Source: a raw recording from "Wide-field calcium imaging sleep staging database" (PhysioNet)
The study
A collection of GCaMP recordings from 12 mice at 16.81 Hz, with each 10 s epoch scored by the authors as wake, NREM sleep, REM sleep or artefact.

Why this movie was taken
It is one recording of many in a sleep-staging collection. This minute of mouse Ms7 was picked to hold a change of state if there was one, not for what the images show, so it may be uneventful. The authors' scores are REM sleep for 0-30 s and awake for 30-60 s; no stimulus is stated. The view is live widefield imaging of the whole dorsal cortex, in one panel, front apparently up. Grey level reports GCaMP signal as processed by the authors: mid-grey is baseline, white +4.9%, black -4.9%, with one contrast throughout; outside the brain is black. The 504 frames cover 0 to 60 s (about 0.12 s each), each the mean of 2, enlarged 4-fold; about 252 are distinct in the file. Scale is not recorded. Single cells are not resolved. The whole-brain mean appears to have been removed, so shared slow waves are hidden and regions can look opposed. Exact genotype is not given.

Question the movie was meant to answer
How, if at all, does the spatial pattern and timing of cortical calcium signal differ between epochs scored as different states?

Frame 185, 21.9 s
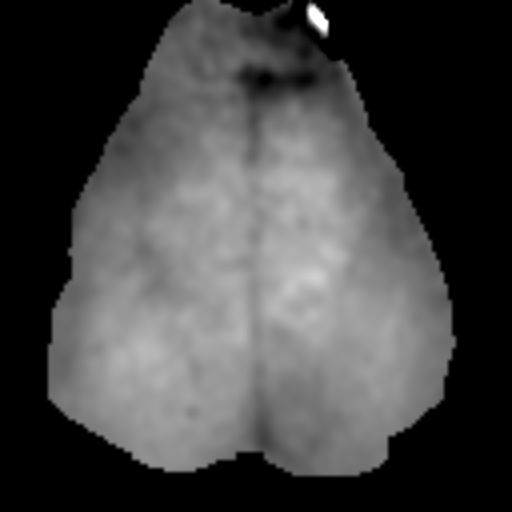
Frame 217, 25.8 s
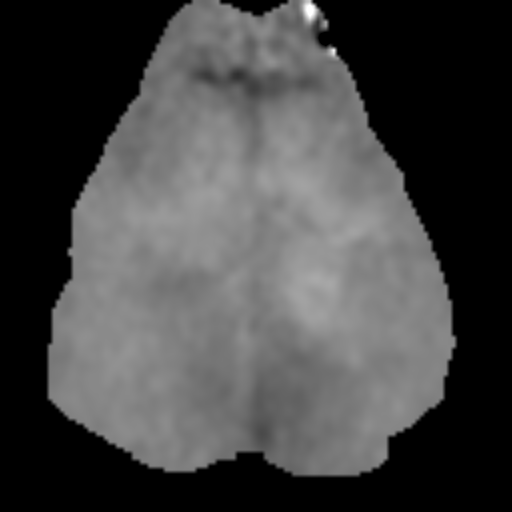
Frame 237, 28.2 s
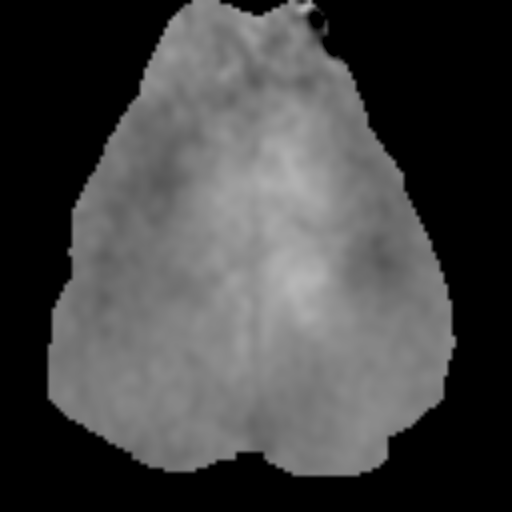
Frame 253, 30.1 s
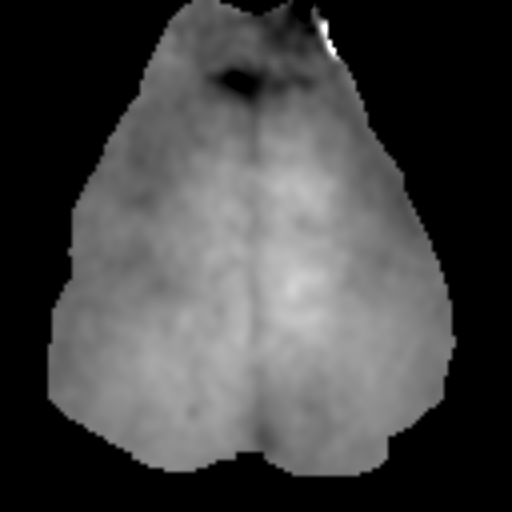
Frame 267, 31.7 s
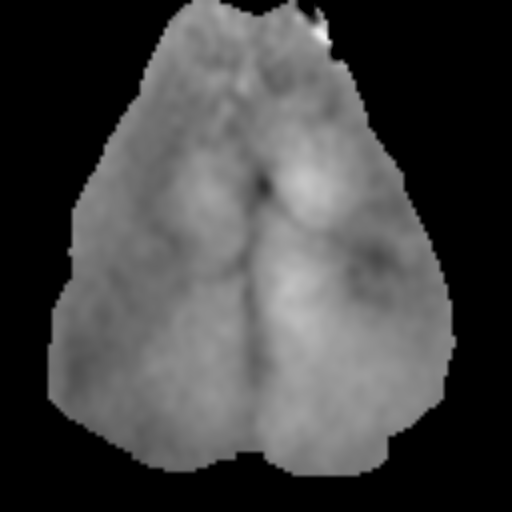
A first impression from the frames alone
Dark seams may partly report the brain-wide calcium rise that mean removal hid. Frames: at 21.9-23.9 s the midline, frontal seam, right olfactory bulb region and both lateral margins darken together while medial cortex brightens. At 30.8 s the same happens except that marginal darkening is weaker. At 33.2 s the bulb region brightens while lateral cortex falls, and at 56.4 s the bulb region and seam brighten while parietal cortex falls. Even at 3.3-3.6 and 10.3 s the posterior midline is a pale line between low visual areas, and at 5.1 and 8.5 s it is a dark line beside raised cortex. Inference: if a common mean was subtracted, tissue with little GCaMP response would show the inverse of that mean. The seams could then mark hidden global calcium rises (about 22 and 30 s, possibly arousals) and falls (about 33 and 56 s). The notes considered only blood and movement. The left-to-right shift of the seam at 30.1-30.8 s and its saturation show that this cannot be the whole explanation.

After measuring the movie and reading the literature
Dark brain seams: poor gauge of hidden calcium
Dark patches at the front and edges of a sleeping mouse's brain image really do wax and wane together around waking, but the big midline vein does not join in as expected and the pattern is clear in only one of five other recordings, so they are better explained as leftover blood and movement signals than as a mirror image of a hidden brain-wide calcium rise.

The test that would settle this, comparing the seams with the removed brain-wide mean, cannot be run: there is no unsubtracted recording, reflectance or EEG/EMG. What follows is indirect.

Around a scored REM-to-wake change in one mouse, the olfactory bulb region, frontal seam and frontal margins darken and brighten largely together. In 15 of 15 bulb swings at least four of six other sites move the same way, and in 14 of 15 at least five do. At 22 s the left bulb falls 1.85%, the right bulb 3.19% and the frontal margins about 1%. The brain mean is constant to 0.009%, so a common signal was removed, and opposition between these sites and cortex is largely forced.

The reader proposed that tissue with little GCaMP response shows the inverse of a hidden calcium rise. The agreement among sites, and the zero lag between left bulb and left margin, favour some common cause. Four results count against this one.

First, the midline sinus is not inverted. It looks dark against its flanks, but its own brightness moves opposite to the bulb in 9 of 15 swings. At 31.6 s sinus and bridging veins stay dark after bulb and seam have recovered (one event).

Second, sizes differ about ten-fold at 22 s, and the right bulb exceeds the left in 15 of 15 swings. Partial GCaMP response could explain some of this.

Third, hidden NREM slow waves should appear inverted at these sites. Their shared 0.5-2.2 Hz signal is at most 0.035% in five of five movies from three mice, while a 0.1% inverse added before 8-bit rounding was recovered in 50 of 50 draws. This assumes the hidden mean held slow waves above 0.1%.

Fourth, the slow covariation is clear in only one of five other movies, from the same mouse.

The same laboratory's toolbox regresses the global signal. In simulation this leaves no inverse in silent pixels, whereas subtraction leaves a perfect one. Whether this record was regressed is inferred.

The best explanation is residual blood volume plus movement, about 60% likely. Blood volume is high in REM and reverses within seconds of waking, and the saturated seam's dark centre slides sideways. Against it, the published pipeline corrects for haemoglobin, and the right margin sometimes leads. The nearest opened paper, PMC12119086, suspects a sagittal sinus contribution to occlusion of fluorescence; only this instance is new. Global calcium rises at 22 and 30 s may have occurred, but the seams do not establish them.

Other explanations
1. Inverse of a subtracted common calcium mean (the reader's idea), about 12%.
For: 14 of 15 swings with at least five of six sites in agreement; bulb-rim zero lag and r 0.65-0.91; bulb-seam r 0.86-0.88. Opposition to cortex (about -0.9) is largely forced by zero mean.
Against: raw sinus opposite in 9 of 15; right bulb larger than left in 15 of 15 (1.05-2.30 fold) and a roughly ten-fold spread at 22 s (-3.19 to -0.31), although partial GCaMP response in some sites could produce unequal sizes; absent in 4 of 5 other movies. In NREM, shared 0.5-2.2 Hz signal is at most 0.035% in 5 of 5 movies (3 mice), whereas an inverse of 0.1% injected before 8-bit rounding was recovered at 0.079% or more in 50 of 50 draws. At 0.05% the test is not decisive in Ms9_fc7. It assumes the hidden mean contained more than 0.1% of slow waves, which is inferred.
The laboratory's toolbox regresses the global signal and does not subtract it. In simulation a non-responsive pixel correlates -1.00 with the hidden mean after subtraction and 0.00 after regression. That this record used regression is inferred.

2. Mainly movement or edge effects, about 20%.
For: moving saturated seam, flickering right frontal edge, peak near 3 Hz. Against: smooth multi-second swings in both bulbs, sharp vein pattern at 31.6 s.

3. Real olfactory-bulb calcium, about 8%.
For: Thy1-GCaMP6 lines label the bulb. Against: rims and left seam usually move with it; genotype not given.

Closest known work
Nearest: PMC12119086 (opened, passages): GFP fluorescence changes from haemodynamic occlusion over mouse dorsal cortex, with a suspected superior sagittal sinus contribution in ACC. Same kind of artefact; awake behaviour, no sleep, no mean removal. What is left as new is only this instance around a REM-to-wake change, and the cause here is inferred.
PMC9976616 (opened, passages; same laboratory's toolbox, 16.8 Hz): haemoglobin correction, then global signal regression; names motion and pulse as what it removes. The passages read do not mention seams.
PMC5648115 (opened, passages): global signal regressed from every pixel; delta peak near 1.5 Hz that falls on waking from anaesthesia.
PMC9653484 (opened, passages): cortex-wide imaging in sleep with global signal removed by linear regression.
PMC7758068 (opened, passages): blood volume rises in REM and reverses within seconds on waking; direct haemodynamic measurement, no GCaMP seam analysis in the passages read.
PMC4177405 (opened, passages): GCaMP6 expression in the olfactory bulb of Thy1 lines.
PMC4923135 (abstract opening only): reports that global signal regression may introduce spurious negative correlations in fMRI.

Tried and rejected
- Seam-cortex correlation as evidence: rejected, zero mean forces opposition.
- Seam sizes from a check as an amplitude test: dropped, because almost all seam pixels saturate at some time; repeated on unsaturated sites.
- Shared slow-wave inverse in NREM: not found; the injection control was repeated before 8-bit rounding because one grey step is 0.016-0.044%. In NREM versus wake there is no consistent excess: lower in Ms7_fc10 and Ms7_fc3, slightly higher in Ms7_fc8 and in one of two Ms9_fc7 segments.
- Sinus lag: suggestive only, since the event window was asymmetric (-0.95 to +1.9 s).
- Processing: mean removal can itself produce the cortex opposition, and the averaging of 2 frames hides timing below about 0.12 s. The 60 s excerpt does not show how weights were fitted over the run. Enlargement and 8-bit scaling do not create the multi-second swings, but they clip the seam.

